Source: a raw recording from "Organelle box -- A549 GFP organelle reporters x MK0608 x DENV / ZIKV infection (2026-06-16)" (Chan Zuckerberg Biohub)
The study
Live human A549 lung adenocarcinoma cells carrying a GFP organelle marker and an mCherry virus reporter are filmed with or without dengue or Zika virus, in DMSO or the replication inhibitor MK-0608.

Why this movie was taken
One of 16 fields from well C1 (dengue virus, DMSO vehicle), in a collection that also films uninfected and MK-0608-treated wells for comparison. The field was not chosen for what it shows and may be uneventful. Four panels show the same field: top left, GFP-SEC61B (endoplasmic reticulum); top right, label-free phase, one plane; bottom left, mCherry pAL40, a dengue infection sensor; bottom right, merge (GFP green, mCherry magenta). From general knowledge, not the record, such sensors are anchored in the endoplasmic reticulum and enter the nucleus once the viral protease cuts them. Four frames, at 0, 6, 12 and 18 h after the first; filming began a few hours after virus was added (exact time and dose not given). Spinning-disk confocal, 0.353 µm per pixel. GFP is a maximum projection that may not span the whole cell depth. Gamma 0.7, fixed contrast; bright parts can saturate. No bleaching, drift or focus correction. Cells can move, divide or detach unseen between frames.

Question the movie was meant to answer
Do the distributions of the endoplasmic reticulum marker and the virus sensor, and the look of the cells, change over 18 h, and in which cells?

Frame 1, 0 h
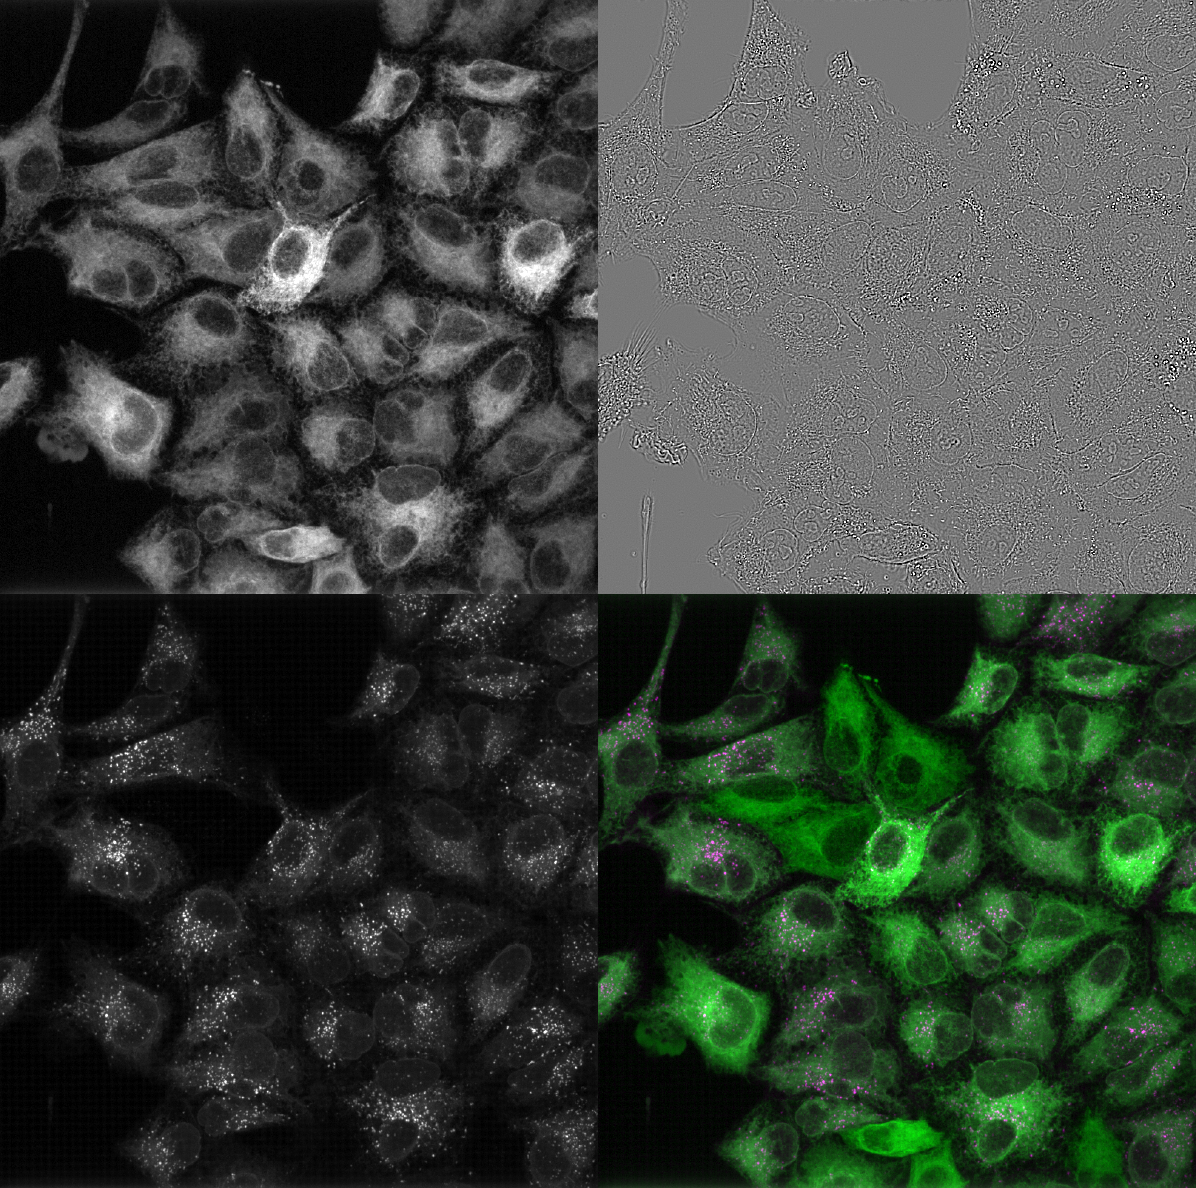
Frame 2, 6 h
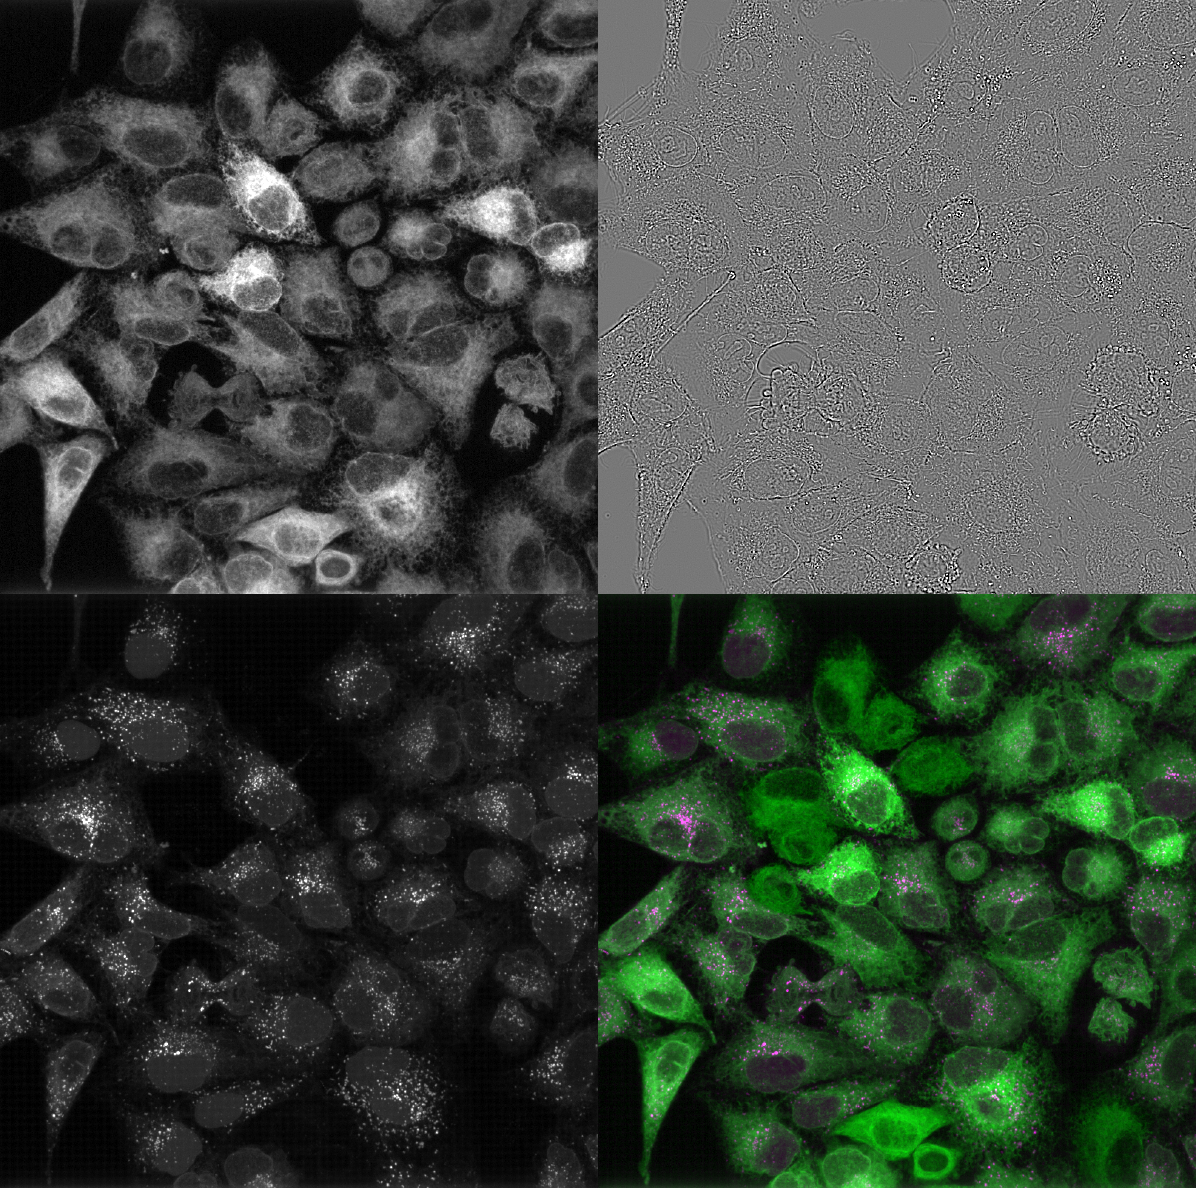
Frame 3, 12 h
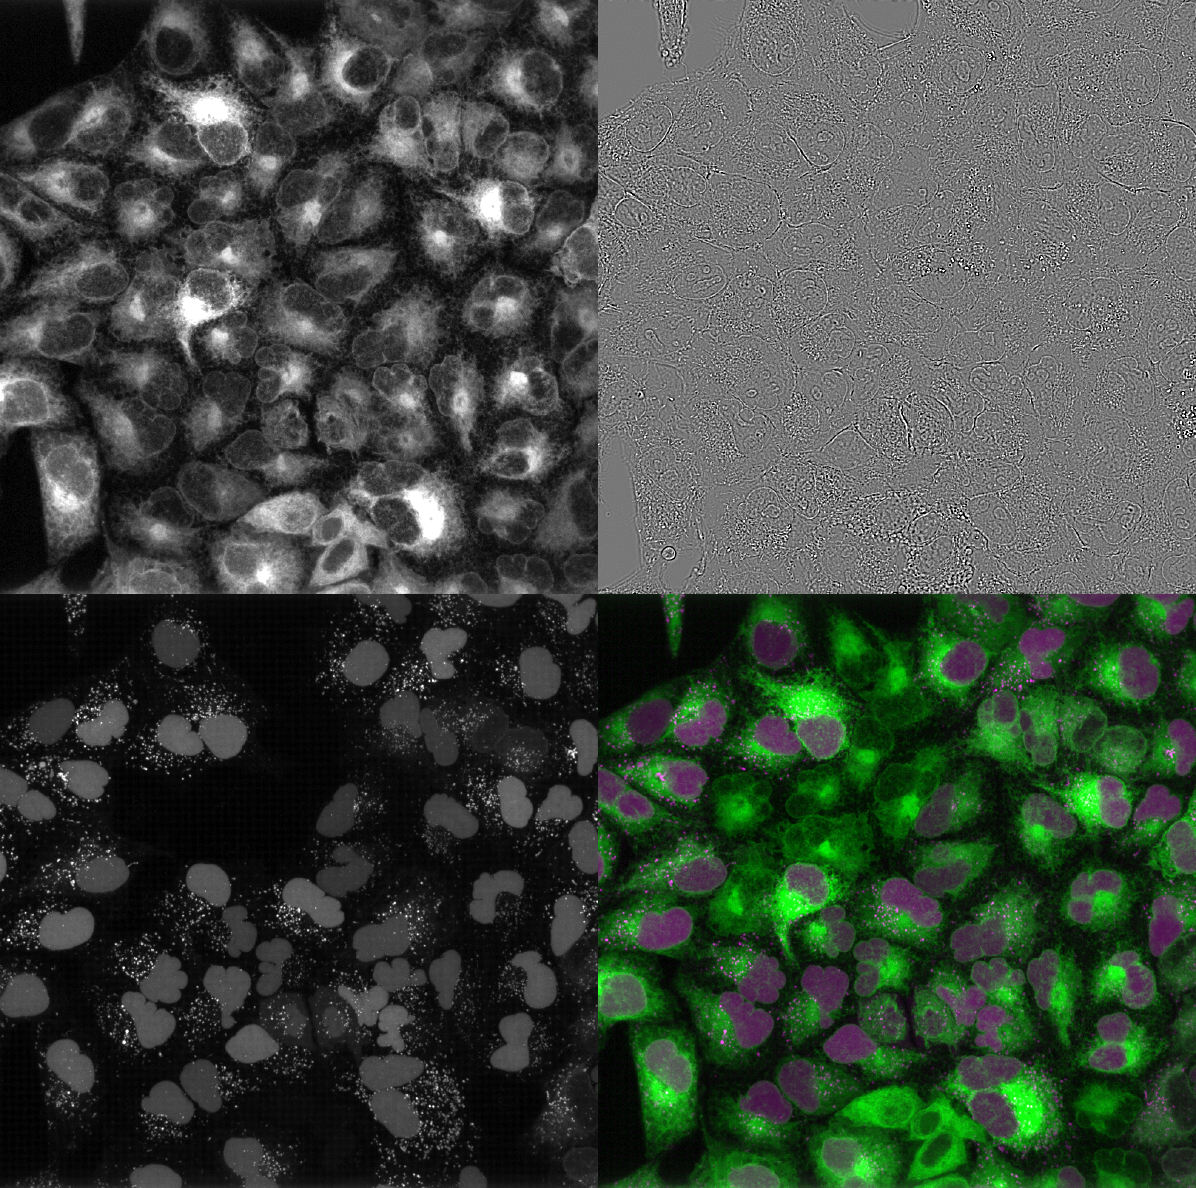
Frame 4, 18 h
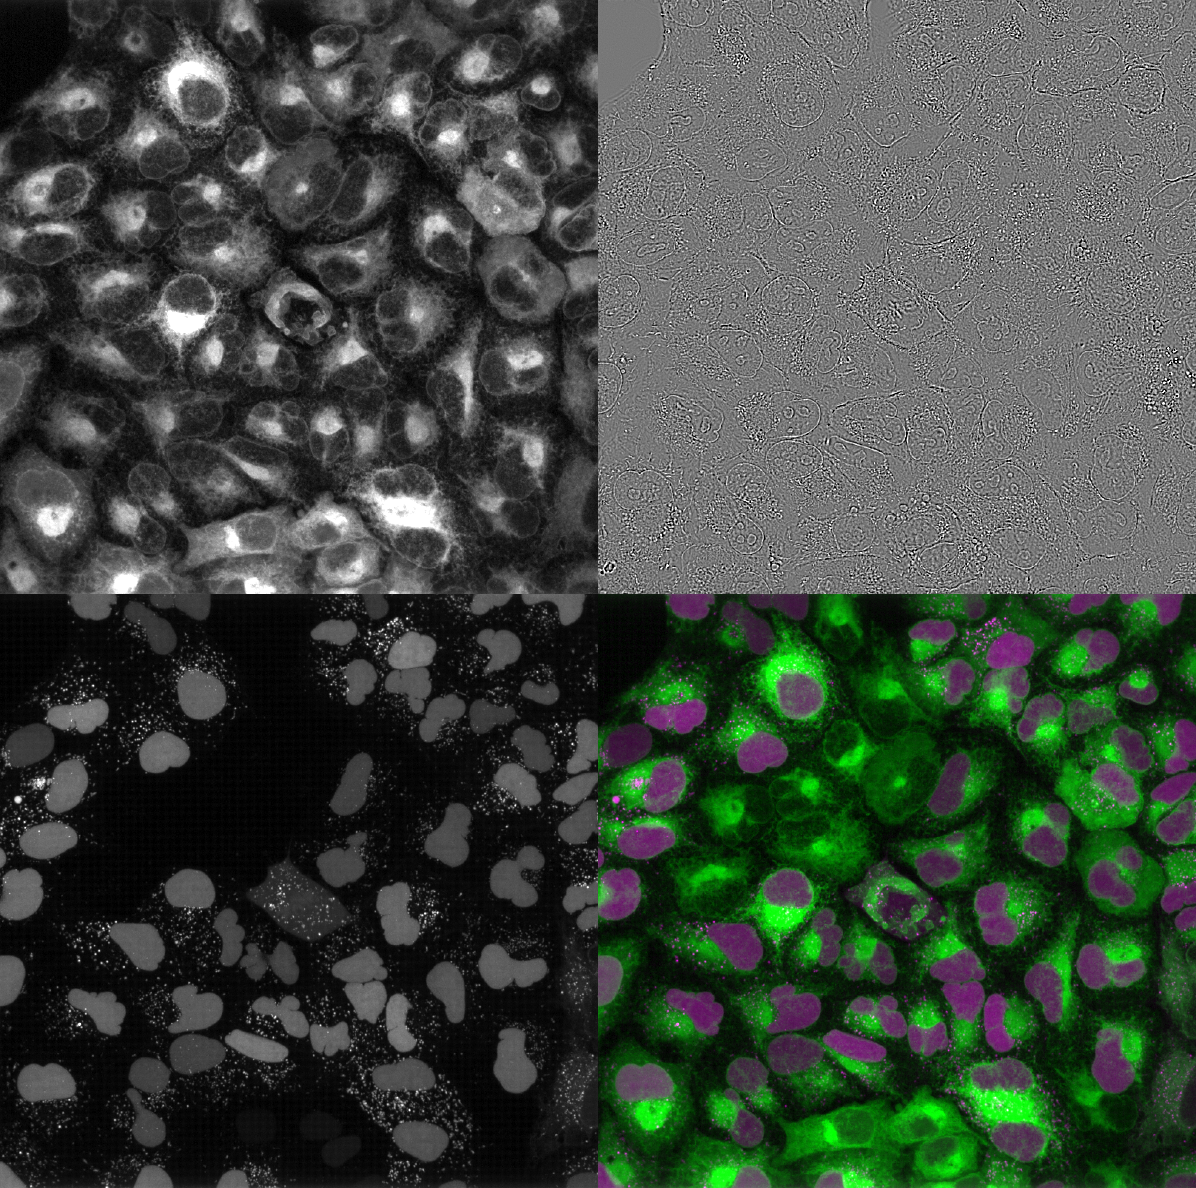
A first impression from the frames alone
Sensor cleavage without ER compaction: bright nuclei in cells whose SEC61B stays spread. Seen: at 18 h most cells with mCherry-filled nuclei have a dense SEC61B mass beside the nucleus, but two adjacent smooth-edged cells have filled nuclei and SEC61B spread through the whole body. Established: cleavage needs active NS2B-NS3, which incoming viral RNA can supply by translation alone. Inference: protease activity and ER gathering may have different thresholds, so these cells could be held at an earlier step, or their ER mass may have dispersed. The earlier comparison with an MK-0608 field, where nuclei fill while ER stays spread, fits a threshold. Alternatives are rounding before mitosis, early death, or two daughters sharing one history.

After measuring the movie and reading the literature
Some dengue-infected cells un-gather their packed ER
The two odd dengue-infected cells were probably not stuck at an early step: six hours earlier the cells that match them had the usual dense lump of endoplasmic reticulum beside the nucleus, and by 18 h its marker was spread through a larger, smooth-edged cell while the nucleus kept its infection signal.

First, what is missing. Cells were not followed continuously, the GFP is a maximum projection, and no viral protein, death marker or ultrastructure was imaged. A shuffled-match test also came out against using counts as proof: 8 of 41 compact nuclei became spread, and random pairing would give about 9.5. The case rests on recognising individual cells.

Dengue rebuilds the endoplasmic reticulum (ER) of its host. Here most cells whose protease sensor has filled the nucleus carry a dense ER mass beside it by 18 h. The first reader noticed two neighbours with filled nuclei but spread ER, and suggested they were held at an earlier step.

The observation is right. These are the only 2 of 40 scored nuclei with a compaction index below 2; the field median is 4.67. The interpretation fails on history. The matching cells at 12 h already had filled nuclei and compact masses; their index fell from 5.21 to 1.52 and from 6.29 to 1.98 while the field median rose. The lower cell keeps a distinctive C-shaped nucleus with sensor puncta in its gap. They seem to have passed gathering, not stopped short of it.

The same change appears in two cells with unusual lobed nuclei in C_1_6, two in C_1_11 and, less securely, one in C_1_12. By index plus eye that is 7 of 41 compact nuclei in four fields of a single well. One sensorless cell in the main field also does it. The MK-0608 field cannot test dispersal because 0 of 13 matched nuclei were compact.

The cells widen, the ER marker reaches a smooth edge and a small dense remnant often stays. The sensor stays in lobed nuclei, which argues against mitosis and rupture; nuclei darker than cytoplasm argue against wholly free GFP. Projection could exaggerate the change if the mass flattened or left the imaged slab, and saturation hides the upper cell's true starting brightness. Early pre-death swelling, ER vesiculation and ordinary re-spreading remain open; cause is untested.

No paper accompanies the data. The nearest paper opened, PMC10754076, describes the gathering and an "irreversible trend" of centralisation. Dengue convoluted membranes depend on VCP (PMC8540793), so loss is plausible. I found no report of spontaneous loss, but read passages, not whole papers.

Cleavage without compaction does fit the MK-0608 field; these two cells are not evidence for it. Decisive test: full z-stacks every 10-15 min with a second ER marker and death dye, then NS3 and double-stranded RNA staining of the same cells.

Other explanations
1. Protease threshold, cells held before ER gathering (first reader): about 7% for these cells. Against: compact at 12 h with nuclei already filled. Separately, filled nuclei with spread ER do occur under MK-0608 (index median 2.2; uninfected 2.38).
2. Wrong matching or projection effect: about 15%. The shuffled-match count cannot exclude mismatch; nuclear shape and brightness argue against. A mass flattening or leaving the projected slab could lower its peak.
3. Entry into mitosis: under 3%. Sensor confined to lobed interphase-type nuclei; footprint larger.
4. Ruptured or completed death: about 3%. A dying cell in the same field leaks mCherry; these do not. Early pre-lytic swelling or ER vesiculation is not excluded and may be the mechanism of dispersal.
5. Free GFP cut from SEC61B: about 10% as the cause of spreading. Nuclei stay darker than cytoplasm, which argues against wholly free GFP.
6. Two daughters sharing one history: unlikely for this pair; separate cells about 90 px apart at 12 h, with two apparent counterparts at 6 h. Other fields show it too.

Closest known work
Nearest: PMC10754076 (opened, passages). Live imaging shows flavivirus ER clusters growing, merging and converging in a perinuclear compartment, also for dengue. Same: gathering. Differs: it notes division of ER clusters was hardly observed, "implying the irreversible trend of ER centralization"; left as new is apparent loss of the central mass in single untreated infected cells.
PMC9640912 (opened, passages): ER-anchored dengue protease reporter enters nuclei from about 8 h; perinuclear ER signal rises with it. No later fall in the passages read.
PMC8540793 (opened, passages): dengue convoluted membranes need VCP activity, shown with 4 h inhibitor and EM; cites Zika work linking CM loss to more apoptosis. Here no inhibitor.
PMC7708840 (opened, passages): Zika dense central ER matrix; no dispersal in passages read.
PMC11938384 (abstract only): ER vesiculation in dying tumour cells; no virus.

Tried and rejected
Automated fall counts as proof: rejected. 8 of 41 observed against about 9.5 by shuffled matching; >=1.7x falls 13 and rises 25 of 112. Only about half of nuclei were matched. Of the 8 falls, 2 in C_1_11 show a 95th percentile that did not itself fall (a false one and x362,y297, which shares its territory with a compact neighbour).
Hand-outline control (450,243) fell 2.84->1.51 although its mass persists: outline overlaps a bright neighbour at 12 h and the mass fills the outline at 18 h; its ring index rose 4.55->6.48. Hand-outline indices are secondary.
Summed GFP roughly constant (0.98-1.19 in 5 cells) was not kept as evidence of conserved protein: a maximum projection does not measure total content.
Fixed-level dense area: falls in all 7 cells, but also in one control. Nuclear threshold failed for dim C_1_6 nuclei at 12 h.
A C_1_12 smooth cell spread at both 12 and 18 h has no visible sensor and no compact stage was seen. D_1_4, A_1_1, B_1_1, B_1_2 not opened (limit).

